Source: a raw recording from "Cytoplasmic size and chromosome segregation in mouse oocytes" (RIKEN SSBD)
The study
The authors artificially halve or double the cytoplasm of mouse oocytes, film them alongside controls, and test whether cytoplasmic size affects the acentrosomal spindle and chromosome segregation in meiosis I.

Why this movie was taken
It is one of many recordings made to compare oocytes of different cytoplasmic size. Whether this one is halved, doubled or control was not recorded. Left panel: confocal fluorescence, a maximum projection of 11 planes 4 µm apart, so depth is lost. Markers are not named in the archive; green (EGFP channel) is probably spindle microtubules and magenta (mCherry channel) probably chromosomes, both inferred. Right panel: transmitted light, middle plane only. 200 frames, about 5.02 min apart, 0 to 1000 min; the stage at the first frame is not recorded. The field is 53 µm, so parts of the cell can lie outside it. Whole-field jumps are probably microscope re-centring. Images are smoothed (gamma 0.8), contrast is fixed per channel for this movie, bleaching is uncorrected, and 19 missing frames are black. It was not chosen for what it shows and may be uneventful.

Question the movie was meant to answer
How do the spindle and chromosomes behave over time in an oocyte of a given cytoplasmic size, and does size make a difference?

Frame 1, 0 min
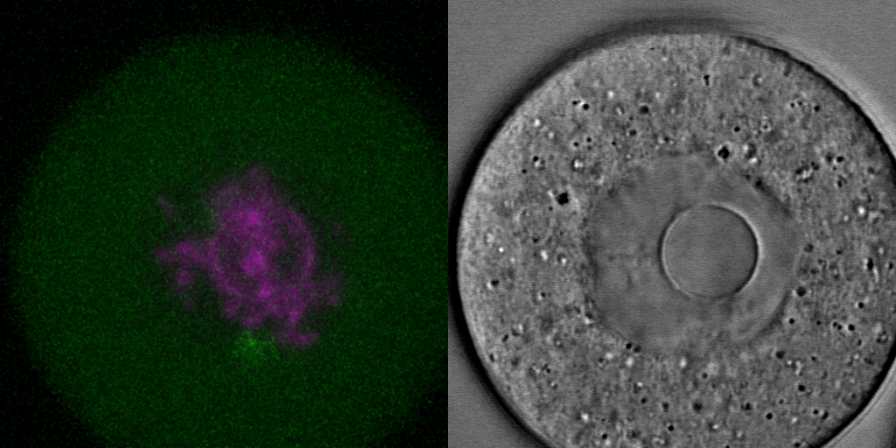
This is a mouse oocyte at the germinal-vesicle stage, probably close to resuming meiosis I. Its large nucleus still keeps cytoplasmic granules out of the clear nucleoplasm, and a round, intact nucleolus sits inside. The chromatin, presumably the mCherry signal, wraps the nucleolus as a rim and spreads outward as diffuse clumps, so compact bivalents have not formed. The nuclear border looks slightly uneven, but transmitted light alone cannot show whether the envelope is weakening.

Mouse oocytes lack centrioles; in other work, acentriolar microtubule-organizing centres (MTOCs) and chromosome-driven nucleation build the spindle after Cdk1 activation dissolves the envelope. The brightest EGFP focus, beside the nucleus, is probably such an MTOC with its microtubules, and a fainter streak crosses the nuclear region; elsewhere the signal is diffuse, as expected of mostly unpolymerized tubulin or unbound microtubule-associated protein. Normally, the spindle then becomes bipolar, aligns the bivalents, moves to the cortex, and at anaphase segregates homologues into egg and polar body.

Changing cytoplasmic volume alters the supply of spindle components and the dilution of nuclear factors and checkpoint signals around the same chromosomes. The visible arc suggests a diameter near 53 µm, small for a full-grown oocyte (commonly 70–80 µm), so this is probably a halved cell, though the outline alone leaves that unconfirmed.

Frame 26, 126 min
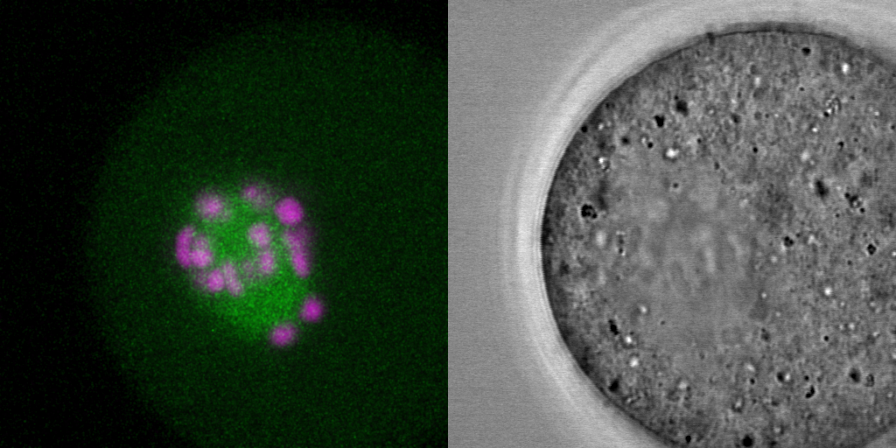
The oocyte has entered meiosis I, built a microtubule ball and lost its central position, but has not yet aligned its chromosomes. At 5-10 min microtubule patches line one side of the still-intact nucleus, probably perinuclear MTOCs. By 15 min the clear nucleus and nucleolus are gone and chromatin is compacting into a main cluster plus a few outliers, consistent with Cdk1-driven breakdown. Microtubules are sparse at first, gather around the chromosomes at 40-60 min, and form a dense mass by 85 min, probably from MTOCs plus chromosome-driven nucleation.

As the mass grows, the cluster opens into separate bivalents, many displaced to its surface, as in the prometaphase belt described in other mouse oocytes (PMC12457643). The mass is elongated at 65-95 min, about 24 by 12 µm, but rounder by 121-126 min; it may have remodelled or turned within the projection. No focused poles or metaphase plate are evident.

Between 40 and 75 min the assembling spindle shifts from about 1 to 11 µm off the oocyte's centre. The nucleus was central in a sharp middle-plane outline, so this is probably a real displacement, which rolling alone cannot produce. In other oocytes formin-driven actin moves the spindle (PMC6959240); nothing here reports the force. The nearly complete outline, about 53 µm across, strengthens the halved-cell inference.

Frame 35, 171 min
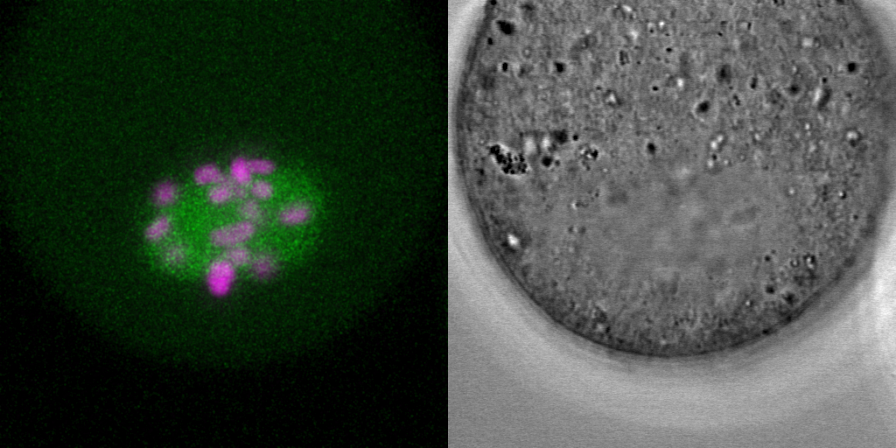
The oocyte is turning its microtubule ball into a bipolar spindle while it remains in prometaphase. From 141 to 156 min the mass elongates into an oval, with microtubules extending past most bivalents at both ends. It stays oval through 171 min, about 22 by 15 µm, so this is sustained remodelling. In other mouse oocytes, kinesin-5 and related motors slide antiparallel microtubules and push MTOCs apart, which probably happens here too. The ends are still broad, as acentriolar poles often are.

Bivalents are still scattered along the spindle and over its surface. Several look elongated along its axis by 151-156 min, suggesting that they are being oriented or stretched, but no metaphase plate has formed.

The axis swings steadily from oblique to nearly parallel to the nearest cortex, while the spindle's off-centre position shifts around the cell in the same sense. Whole-oocyte rolling probably explains much of this. The spindle's gap from the cortex narrows slightly, from about 11 to 8-9 µm, and its centre lies about 10 µm from the cell's by 171 min; a change of tilt could produce so small a shift, so directed migration is not established.

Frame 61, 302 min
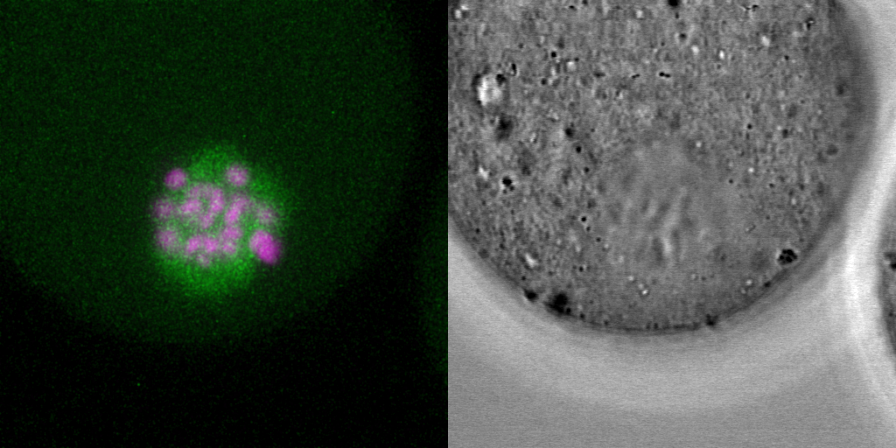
The oocyte is bringing its bivalents to the middle of a bipolar spindle, and a first, still incomplete metaphase-like plate appears. At 191 min several bivalents form a band across the spindle, with a few nearer one end at 191-201 min; by 206-211 min nearly all lie in a band about 6-8 µm thick across a 22 µm spindle seen side-on. Transmitted light shows parallel rods along the long axis. This suggests that homologous kinetochores are being pulled toward opposite poles. From 221 to 256 min the spindle shortens to about 18 µm and looks round with scattered bivalents, probably because it has turned partly end-on to us, although real shortening or loss of alignment is possible in a projection.

By 281-302 min chromosome-poor microtubules lie on opposite sides of the bivalents, supporting a tilted spindle with a broad plate. In other mouse oocytes, chromokinesins and kinetochore attachments drive such congression. The spindle's gap from the cortex narrows to about 5-6 µm in projection and its centre lies 12-13 µm from the cell's, against 10 µm at 171 min, but tilt and rolling leave migration unproven. Chromosomes have not segregated, as expected while checkpoint signalling or immature attachments delay anaphase.

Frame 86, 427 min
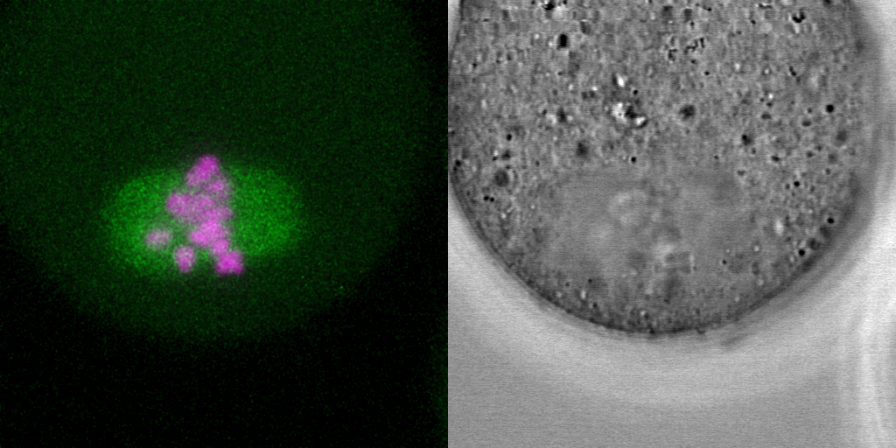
The oocyte now has a well-formed bipolar spindle with most bivalents on a metaphase-like plate, but alignment is incomplete and anaphase has not begun. By 342 min the spindle has come back side-on, about 21 µm long with a chromosome band across its middle, which supports the earlier reading that its round outline was mainly an end-on view. Transmitted light shows rods parallel to the spindle axis at 362 and 407 min, as expected of bivalents stretched between opposite poles.

At least one bivalent leaves or fails to hold the plate. A body on one side lies about 4 µm from the plate's centre at 362 min, 9 µm by 377 min, stays 8-10 µm away to 407 min, is back at 6-7 µm at 412 min and is no longer apart by 417 min. Its recurrence frame after frame suggests one bivalent drifting toward a pole and returning, probably by losing and correcting attachments through Aurora kinases, although rolling could exaggerate the distances. By 427 min two bodies sit beside the plate on the opposite side. Such chromosomes could sustain checkpoint signalling.

Spindle length holds near 21-23 µm, suggesting balanced assembly and turnover. Its projected gap from the cortex varies between about 4 and 8 µm, nearly parallel to it at 427 min, so steady migration is not evident.

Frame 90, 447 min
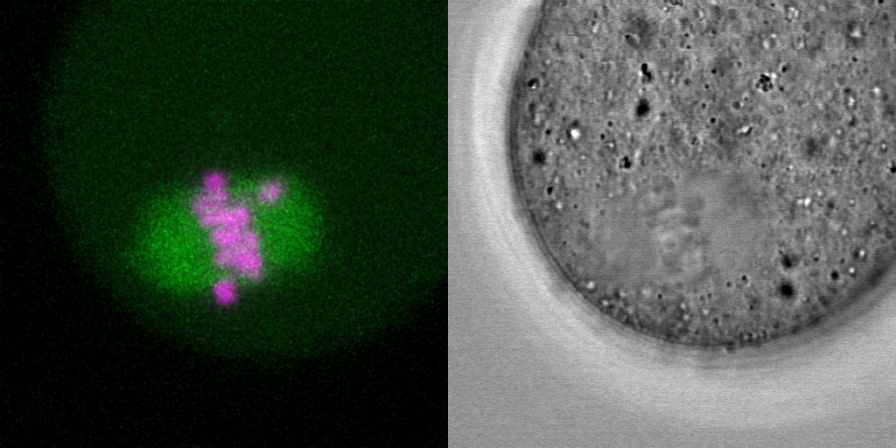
The oocyte holds its bipolar spindle at a metaphase-like stage without entering anaphase, and one chromosome still lies off the plate. The chromosomes form a compact band at 437 min, with none clearly apart. By 447 min one lies at the spindle margin about 6 µm away, while transmitted light shows paired, rod-like bivalents crossing the plate. The compact view may mean brief alignment or only overlap in projection. The outliers at 427 and 447 min are both dim, so they could be the same chromosome, perhaps at the edge of the imaged depth.

The spindle stays about 22-23 µm long, but its axis swings roughly 40-50° between 442 and 447 min. Nearby granules shift in the same sense, so rolling probably explains at least part of this. One spindle end now appears about 3-5 µm from the cortex, too brief a change to establish migration. Unstable attachments could be sustaining checkpoint signalling, though neither is visible here.

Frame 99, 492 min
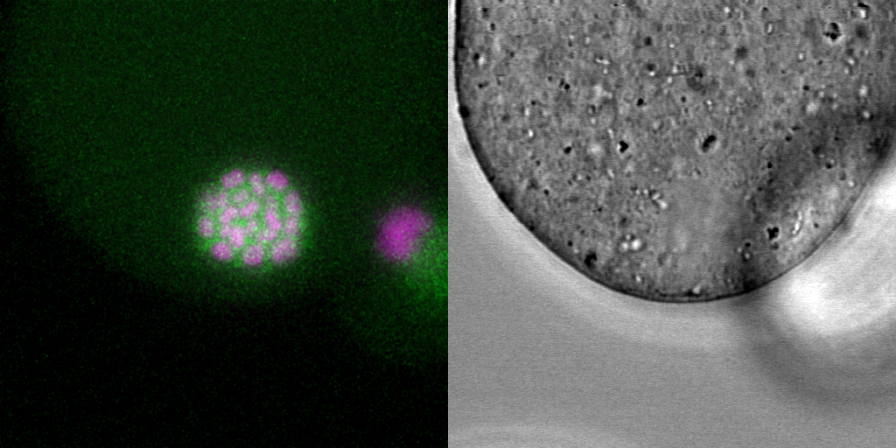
The oocyte turns its spindle pole-first toward the nearest cortex and brings it closer, then shows its metaphase-like plate end-on. The spindle's projected gap from the cortex falls from about 6-7 µm at 437-442 min to roughly 2-4 µm at 467-487 min, and its centre moves farther from the cell's. This fits the cortical positioning that precedes polar-body extrusion in other mouse oocytes, although rolling could bring an already close spindle into profile.

From 452 to 487 min the spindle foreshortens. By 492 min roughly 20 chromosome bodies fill a disc about 12 µm wide, with microtubules between them, close to the 20 bivalents expected in mouse and giving no sign of segregation.

One chromosome lies about 8-10 µm from the plate's centre, at the spindle margin toward one pole, in every frame from 457 to 487 min. Misalignment therefore persists well beyond 447 min, probably through attachment to one pole or none. None stands outside the disc at 492 min: it may have congressed, but displacement along the spindle axis would now be hidden.

The diffuse chromosome mass and microtubule signal now beside the oocyte probably belong to a neighbouring cell or fragment. That body was already approaching by 472-482 min, and no anaphase was seen that could have made it this oocyte's polar body.

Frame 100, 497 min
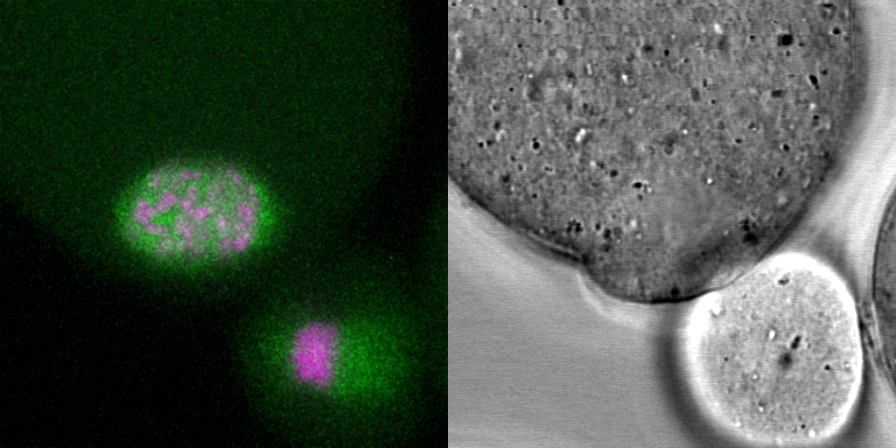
The oocyte is probably entering anaphase I, about 8 h into the recording. In one 5 min step the roughly 20 stout bodies of the end-on plate give way to many smaller, dimmer ones, spread over about 15 by 10 µm within an oval spindle about 18 µm long, as expected if bivalents have split into homologues. Beneath this, APC/C probably triggers securin and cyclin B1 loss, letting separase cut arm cohesin. The spindle has also turned, so two overlapping chromosome sets seen obliquely would not look separate, and tilt or out-of-focus blur remains an alternative.

The cortex nearest the spindle now bulges, with a sharp notch on one side. This fits early polar-body protrusion, driven in other oocytes by chromatin-induced actomyosin, although the adjacent cell may deform the other side.

That neighbour is now clearly a separate body about 20 µm wide with its own chromosome mass, possibly another oocyte's polar body. A chromosome lay off the plate toward one pole only 10 min ago, at 487 min. Unless it aligned within that time, anaphase did not wait for it; in other mouse oocytes the meiosis I checkpoint tolerates a few misaligned bivalents (PMC3898714). How that chromosome segregates cannot yet be judged.

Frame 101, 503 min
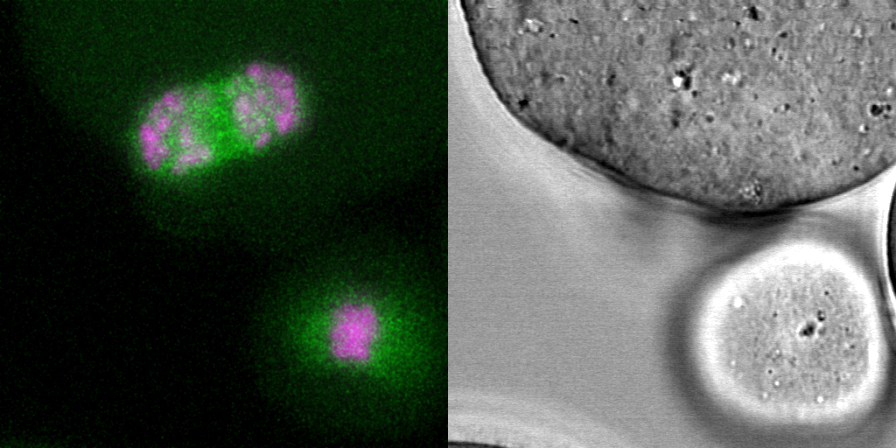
The oocyte is in anaphase I, which confirms the reading at 497 min. Its chromosomes now form two sets with centres about 11 µm apart, and dense microtubules fill the gap as a central spindle. Since 492 min still showed a plate-like disc, homologues probably separated by roughly 1 µm/min or more, although the turn back toward side-on also helps reveal the gap. Cohesin loss along the arms would let kinetochore fibres draw homologues apart while kinesin-driven sliding extends the midzone, though the spindle is only about 19 µm long and not obviously elongated in projection.

Each set looks like a tilted ring with microtubules through its centre, so dimmer chromosomes facing the midzone are probably the ring's far or near side rather than laggards. No chromosome is clearly stranded between the sets, but overlap could hide one.

The cortical bulge has left the middle plane. A faint cytoplasmic lobe and blurred shadow beside the spindle suggest it rolled out of focus, so polar-body protrusion remains unconfirmed.

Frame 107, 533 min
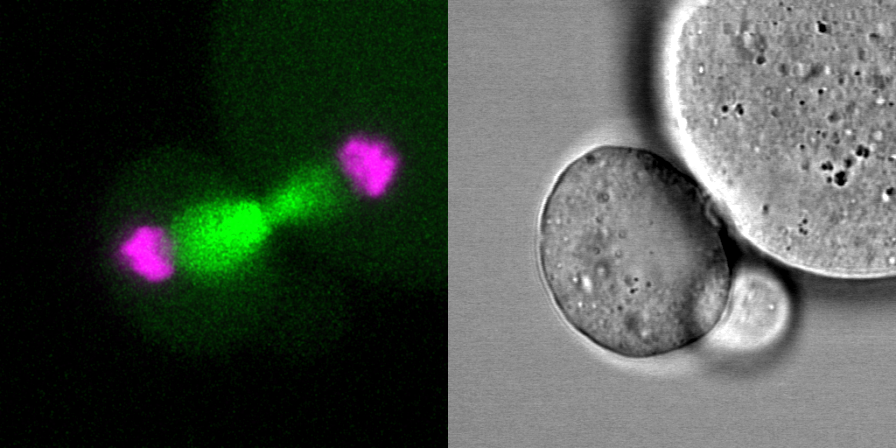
The oocyte has carried out anaphase and is deep into cytokinesis, extruding its first polar body, which confirms the bulge at 497 min as early protrusion. The chromosome sets move from about 11 µm apart at 503 min to at least 16 µm at 508 min, and hold near 28 µm by 528-533 min. Spindle elongation, probably through midzone sliding, must therefore add to the poleward pull.

By 518 min the central microtubules have a narrow waist, and at 533 min it lies where the two cells meet, as expected if a contractile actomyosin ring is bundling them into a midbody; abscission is not shown. Microtubules are thicker and brighter on the polar-body side. The sets compact into similar-sized clumps with no visible laggard, though single-chromosome errors would be hidden.

The polar body, about 22-25 µm wide, is large for this oocyte, perhaps because the cleavage plane lay deeper. A smaller body beside it, without chromosomes, is probably a cytoplasmic fragment.

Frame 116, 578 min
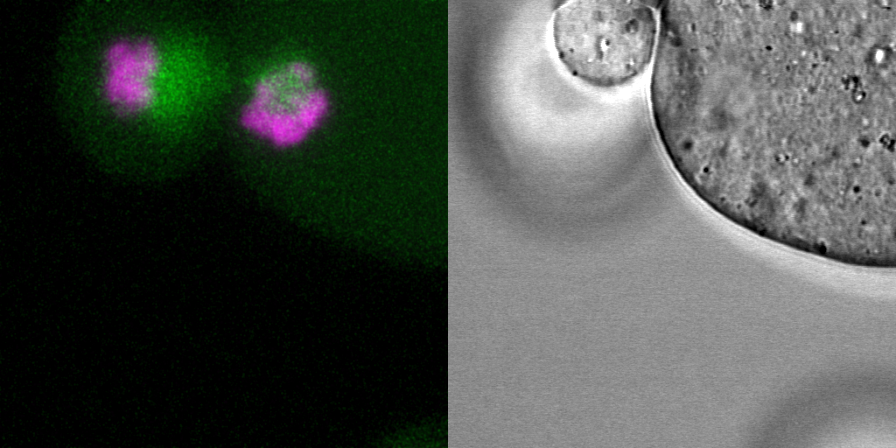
The egg has finished separating the chromosome sets and is probably leaving late cytokinesis to begin its meiosis II spindle. The sets hold near 28 µm apart through 568 min, and a thin dim line crosses the microtubule waist until about 553 min, as in other midbodies where dense matrix hides overlapping microtubules. From 558 to 573 min the central microtubules fade on both sides of the junction, more on the egg side, and thin to a faint strand, suggesting that this array is being dismantled.

Meanwhile, the egg's compact clump loosens: its projected area grows from about 43 µm² at 553 min to 61 µm² at 573 min, with microtubules already gathering within it, and by 578 min it is a ring about 10 µm wide. No nucleus appears, as expected when Cdk1 activity rises again between the meiotic divisions and microtubules reassemble around condensed chromosomes. The polar-body set stays more compact, beside its remaining microtubules.

The visible bridge is gone by 578 min, but abscission is unproven. The sets now appear only about 19 µm apart and the polar body has left the middle plane, so rolling probably foreshortens them and exposes the ring. The chromosome-free fragment remains beside the egg.

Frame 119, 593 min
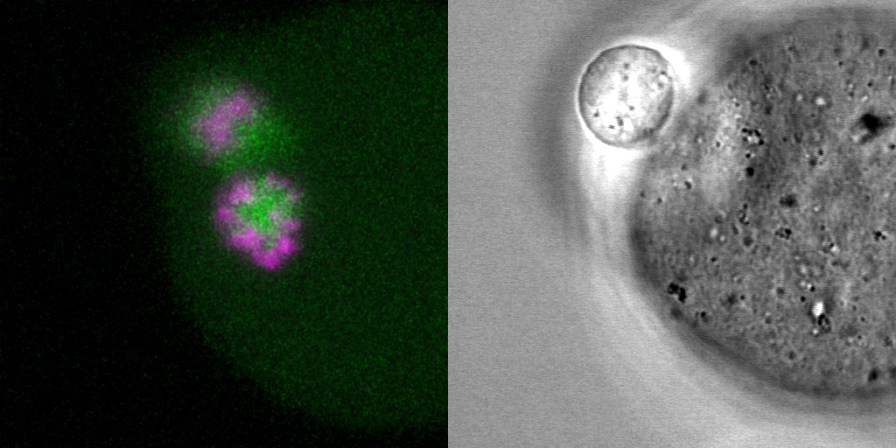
The egg is building its meiosis II spindle inside a ring of condensed chromosomes. Between 578 and 593 min the thick chromosome crescent opens into a more even ring, about 10-11 µm wide, with separate lobes along it, while microtubules at its centre become brighter and denser. This supports the earlier reading: microtubules are probably nucleating around the chromosomes as Cdk1 activity recovers, pushing them to the surface of a small new array. No nucleus forms, and neither two poles nor a metaphase plate can yet be made out. Rolling may also reveal the ring more face-on.

The polar body's chromosomes remain a curved clump, and both their signal and that of the adjacent microtubules dim. Microtubule disassembly may contribute, but the chromosomes dim too, so greater depth probably explains much of it. The sets appear only about 12 µm apart, down from 18 µm, most likely because the polar body is rotating behind or in front of the egg rather than the sets rejoining.

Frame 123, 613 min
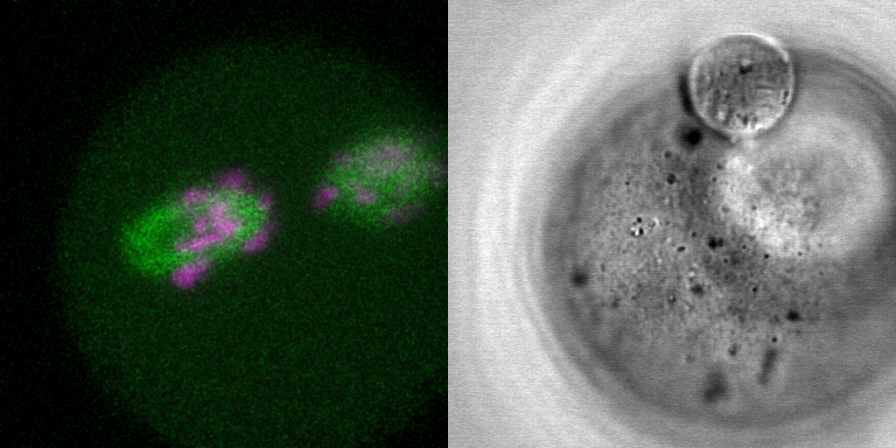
The egg has an elongated meiosis II spindle but is still in prometaphase II, with its chromosomes unaligned. At 603 min microtubules project from the tilted chromosome ring on the side away from the polar body, and by 608-613 min the array is an oval about 18 by 9 µm. Its far end is broad and chromosome-free, while most chromosomes lie in the half nearer the polar body, with some at the surface. Motors probably sort antiparallel microtubules into two poles, but the second is largely hidden among chromosomes. Rolling exposes the array from the side, so part of this length may already have existed, end-on, at 593 min.

The polar body's clump loosens into scattered chromosomes around a rounded microtubule mass, so its dimming at 593 min did not mean lasting disassembly. It probably inherited enough Cdk1 activity and tubulin to attempt its own array. It now overlies the egg's edge out of focus, and the sets' separation of about 20 µm probably reflects rolling.

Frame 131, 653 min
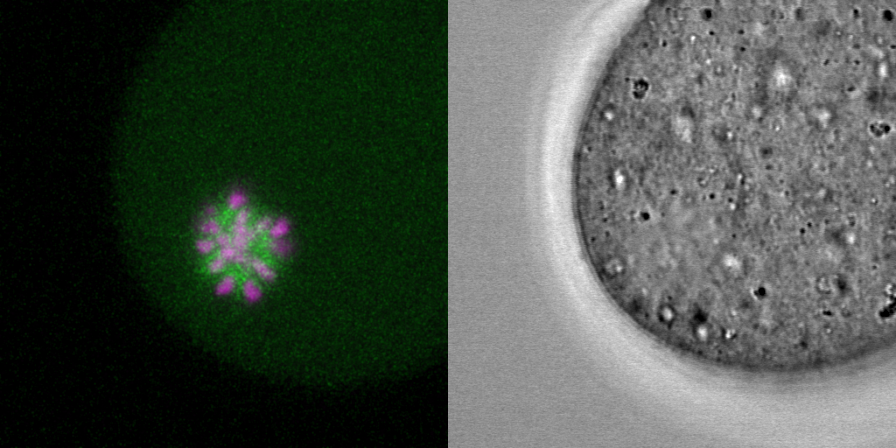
The egg is probably moving from prometaphase II toward a metaphase II arrangement, with its spindle now seen nearly end-on. At 618-623 min the array is still about 18 µm long with one largely chromosome-free end, and one chromosome body stands off its side, about 9 µm from the main group. That end foreshortens through 633-638 min as the body closes to 5-6 µm, and by 648-653 min roughly 15-20 discrete bodies form a rosette about 11-13 µm wide, close to the 20 dyads expected. The outer bodies point radially, as when centromeres are held by the spindle and arms are pushed outward, probably by microtubules and chromokinesins. Microtubules fill the spaces between them.

The granules change completely, so rolling or refocusing probably explains much of this rounding. The rosette could therefore be a congressed plate or chromosomes still spread along the hidden axis; only a side-on view would tell. It holds from 648 to 653 min without segregating.

The rosette's edge lies about 6 µm from the cortex in projection. The polar body is out of view by 633 min, so its own array cannot be followed.

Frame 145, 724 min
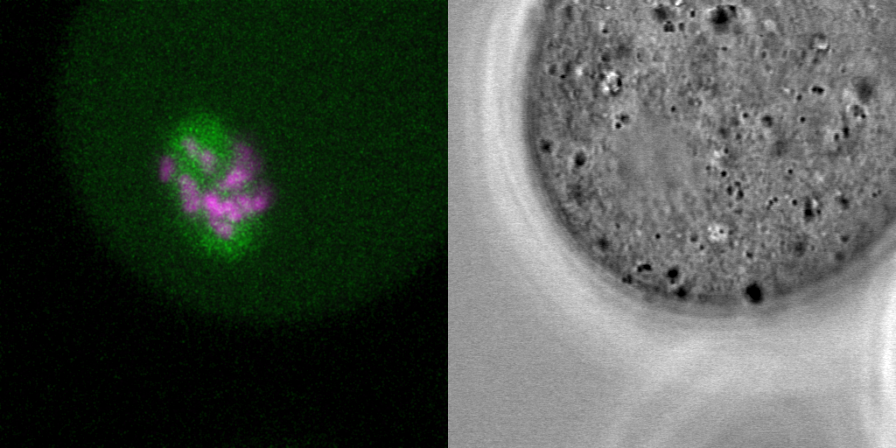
The egg now has a bipolar meiosis II spindle, but its chromosomes probably have not formed a tight plate almost 4 h after anaphase I onset. As the rosette turns toward side-on, microtubules emerge at both ends. By 688-698 min they form a broad cap opposite a smaller one, and at 724 min the spindle is about 17 µm long, near its 613 min length. So the round shape at 653 min was largely an end-on view.

The second pole, hidden among chromosomes at 613 min, is now clear, so motors have probably finished sorting the antiparallel microtubules. Chromosomes cover about 11 µm of the axis, with a dense group nearer one end and others at the surface. This favours incomplete congression over a finished plate at 653 min, although a tilted ring could look similar.

Sister chromatids have not segregated, consistent with prometaphase II or early metaphase II; unfertilized mouse eggs normally arrest at metaphase II through Emi2 inhibiting APC/C. The nearer spindle end comes within about 3-4.5 µm of the cortex at 688-709 min but lies about 6 µm away at 724 min; a gap that reverses this quickly more likely reflects rolling than directed migration.

